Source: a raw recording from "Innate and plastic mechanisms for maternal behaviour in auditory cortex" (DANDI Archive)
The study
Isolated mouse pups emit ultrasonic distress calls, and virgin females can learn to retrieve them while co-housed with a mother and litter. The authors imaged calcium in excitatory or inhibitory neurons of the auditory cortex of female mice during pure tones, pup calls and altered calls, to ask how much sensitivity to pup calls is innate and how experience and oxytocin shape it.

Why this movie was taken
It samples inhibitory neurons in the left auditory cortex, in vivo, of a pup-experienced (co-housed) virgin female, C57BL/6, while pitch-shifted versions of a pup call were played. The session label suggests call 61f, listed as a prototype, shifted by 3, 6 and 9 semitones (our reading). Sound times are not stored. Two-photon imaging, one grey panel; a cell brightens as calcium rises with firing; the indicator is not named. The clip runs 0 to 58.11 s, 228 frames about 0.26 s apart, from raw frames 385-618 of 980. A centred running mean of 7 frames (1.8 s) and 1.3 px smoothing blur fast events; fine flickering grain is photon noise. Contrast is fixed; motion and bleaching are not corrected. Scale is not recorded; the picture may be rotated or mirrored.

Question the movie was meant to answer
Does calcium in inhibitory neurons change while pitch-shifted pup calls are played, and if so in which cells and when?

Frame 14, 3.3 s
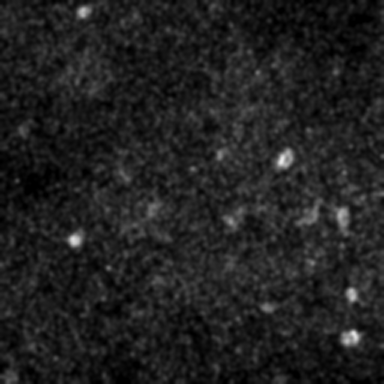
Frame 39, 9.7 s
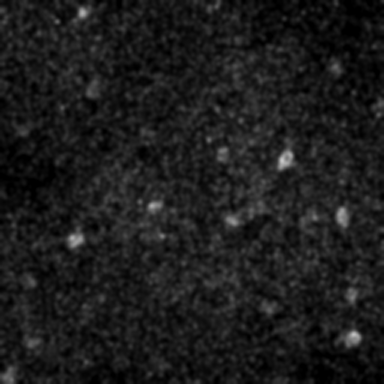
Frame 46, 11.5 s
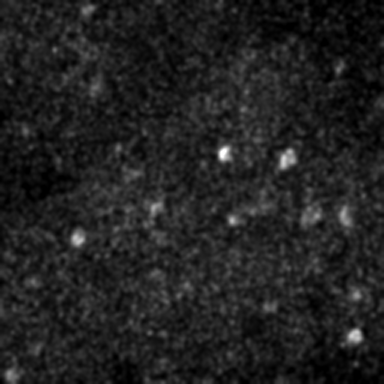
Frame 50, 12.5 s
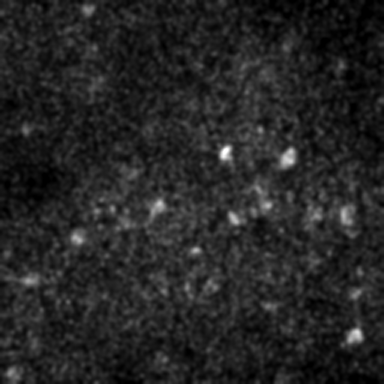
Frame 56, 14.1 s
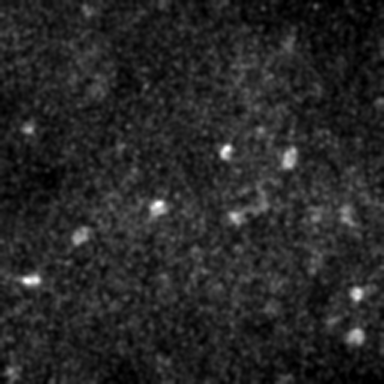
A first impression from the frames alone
Haze of the inhibitory population rises every 10 s or so, in six brief field-wide pulses. Seen: the haze rises near 4, 14, 25, 35, 45 and 56 s. The 35 and 45 s rises come with almost no sideways movement; the 14 s rise is gradual and coincides with displacement, so it is the weakest. Earlier notes report the same spacing and phase in two other mice given pitch-shifted calls, and not in this mouse given ordinary calls. Inference: the pulses follow the playback schedule. Hearing, sound-triggered arousal or twitching, and stray light or electrical pickup locked to the stimulus remain possible.

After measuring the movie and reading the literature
Pup-call recordings pulse on a shared clock
In three of three mice played pitch-altered pup calls, the glow between labelled inhibitory cells in auditory cortex rises for about a second at the same point of an exact 40-frame (10.24 s) cycle (16 of 18 cycles stand out individually), which fits a response to each playback, although the sound times themselves are not stored.

Not tested, because it cannot be: alignment with the sounds (not stored), silent trials, face movements and true focus depth. What follows concerns a recording clock; that the clock is the playback is inference.

The glow between labelled cells does pulse, on a grid shared by three mice. Counting in raw frames, the best of all periods from 15 to 90 frames, at any offset, is 40 frames (10.24 s) with offset zero in 3 of 3 pitch-shift movies, although the clips were cut at different frames. No phase-randomised surrogate of 100 matched it. All 18 cycles are positive and 16 stand out individually; mean rises are 17, 53 and 18% of median haze. With the averaging undone, the rise starts about two frames into the cycle and lasts about a second. Each file holds 24 such cycles plus 20 frames, as a triggered playback would leave.

The first description needs trimming. The 14 s rise is mostly displacement (1.5% locked). Dark patches rise in proportion to their fluorescence. The response is twice as strong on the right of the image, and this map repeats between odd and even trials.

Averaging, fixed contrast and excerpting cannot create this period. The uneven, repeatable map speaks against stray light and a gain step. In-plane movement is not locked, and pulses survive regression on movement and focus in 3 of 3 movies.

Several results go the other way. Somata respond above chance in only one mouse of three (EV31, 13 of 47). Similarity to the mean image dips at the pulse in EV31 and EV44; activity or photon noise could do that, but so could a twitch in depth. Regression removes nearly half of the EV31 pulse. Proportionality to local fluorescence is strong only in EV31. So calcium in out-of-focus processes is the best source, but neither the source nor the drive is shown: sounds readily evoke twitches (PMC13326863).

Three ordinary-call movies do not lock to this grid, and a 17% pulse on it would have been found. Their schedule may differ: this mouse's own calls movie has an unexplained 77-frame periodicity. No claim that ordinary calls fail to evoke the haze is justified.

Every third cycle is weak in two of three mice (p 0.041); this was found after looking and is absent in the third.

The nearest opened paper, PMC5519560, already shows reliable stimulus-locked neuropil in visual cortex. The source paper's text was unavailable. What is left is a new setting for a known kind of signal, and a probable trial clock for files whose sound times are missing.

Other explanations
1. Sound-triggered twitch or arousal driving cortex, 0.25, may coexist. For: sounds evoke whisking and twitches (PMC13326863) and stereotyped movements (PMC9905016); image-template dip in EV31 and EV44. Against: speed and dx/dy show no locked change in 3 of 3 movies (all p>=0.11), but the running mean would hide a fast twitch. Not excluded; needs face video.

2. Brief axial movement making the haze itself, 0.08. For: the same dip; large slow haze rises coincide with displacement in EV40 (k=11), EV40 calls and NV41 calls. Against: pulses survive motion-plus-focus regression in 3 of 3 (13.3, 29.0, 17.2%; p 0.0004 or less), EV44 moves under 1 px, and haze change does not follow speed (r 0.14, 0.08, -0.02). In-plane data cannot exclude z.

3. Additive stray light or pickup, 0.02. Against: dark/bright raw rise 0.58, 0.29, 0.60 against fluorescence ratios 0.58, 0.35, 0.62; uneven repeatable map. Tile regression helps only in EV31 (r 0.74; EV40 0.14, EV44 0.17).

4. Gain or laser step, 0.02. A uniform gain gives equal dF/F everywhere. Against: left/right 0.12/0.27 and 0.15/0.31 in EV40 and EV44; soma medians 0.105, 0.274, 0.108 below surrounds 0.185, 0.467, 0.212, with 2/36, 6/47, 13/61 somata falling. But only 21/36 and 27/47 somata lie below their surround in EV40 and EV31, so somata alone do not settle it.

5. Spontaneous rhythm, 0.01: contradicted by common exact period and phase.

6. Processing artefact: the running mean widens and blurs pulses but cannot make a 40-frame period; windows differ (7, 5, 5) while phase agrees. Fixed contrast and gamma do not vary in time; saturated pixels under 0.2%. Excerpt starts differ and none sets the phase. <0.01.

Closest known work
Nearest: PMC5519560 (opened at passages). Mouse V1 two-photon neuropil gives stimulus responses more reliable than nearby somata, coherent over at least 200 um. Same: broad stimulus-locked haze clearer than most somata. Differs: vision, neuropil not restricted to inhibitory neurons. Left as new: only the setting (inhibitory-labelled auditory cortex, pitch-shifted pup calls) and the recovered 40-frame clock.

PMC6338468 (opened at passages): neuropil of striatal cholinergic interneurons is a mean-field readout of their collective firing. Differs: striatum, microendoscope, no sound.

PMC8387235 (opened at passages): GCaMP6s photometry in left auditory cortex of co-housed virgins hearing pup calls. Differs: not inhibitory, not pitch-shifted.

PMC13326863 (opened at passages) and PMC9905016 (opened at passages): sound-evoked movements and cortical activity; they support the twitch rival.

PMC11538960 (opened at passages): USV responses in L2/3; neuropil subtracted.

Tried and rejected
- Exponential calcium kernel fit for onset: degenerate rise times of about 400-560 frames in EV40 and EV44, poor in EV31; discarded.
- Simple before/after difference on smoothed traces: diluted; replaced by a bump score on deconvolved haze.
- Somatic responses as supporting evidence: above off-grid chance in EV31 only, 1 of 3 movies.
- My first report's use of bright somata against a gain step was too selective: in EV40 two others rise 22% and 41%, and two rise slightly more than their surround.
- Calls movies as negative control: injected pulses of 17% of median haze are detected (p 0.003, 0.001, <0.001), 10% in EV40 calls only at p 0.03, 6% missed; wrong grid possible.
- 77-frame period in EV40 calls: search p 0.01 but about 3 cycles and overlapping displacement; not explained.

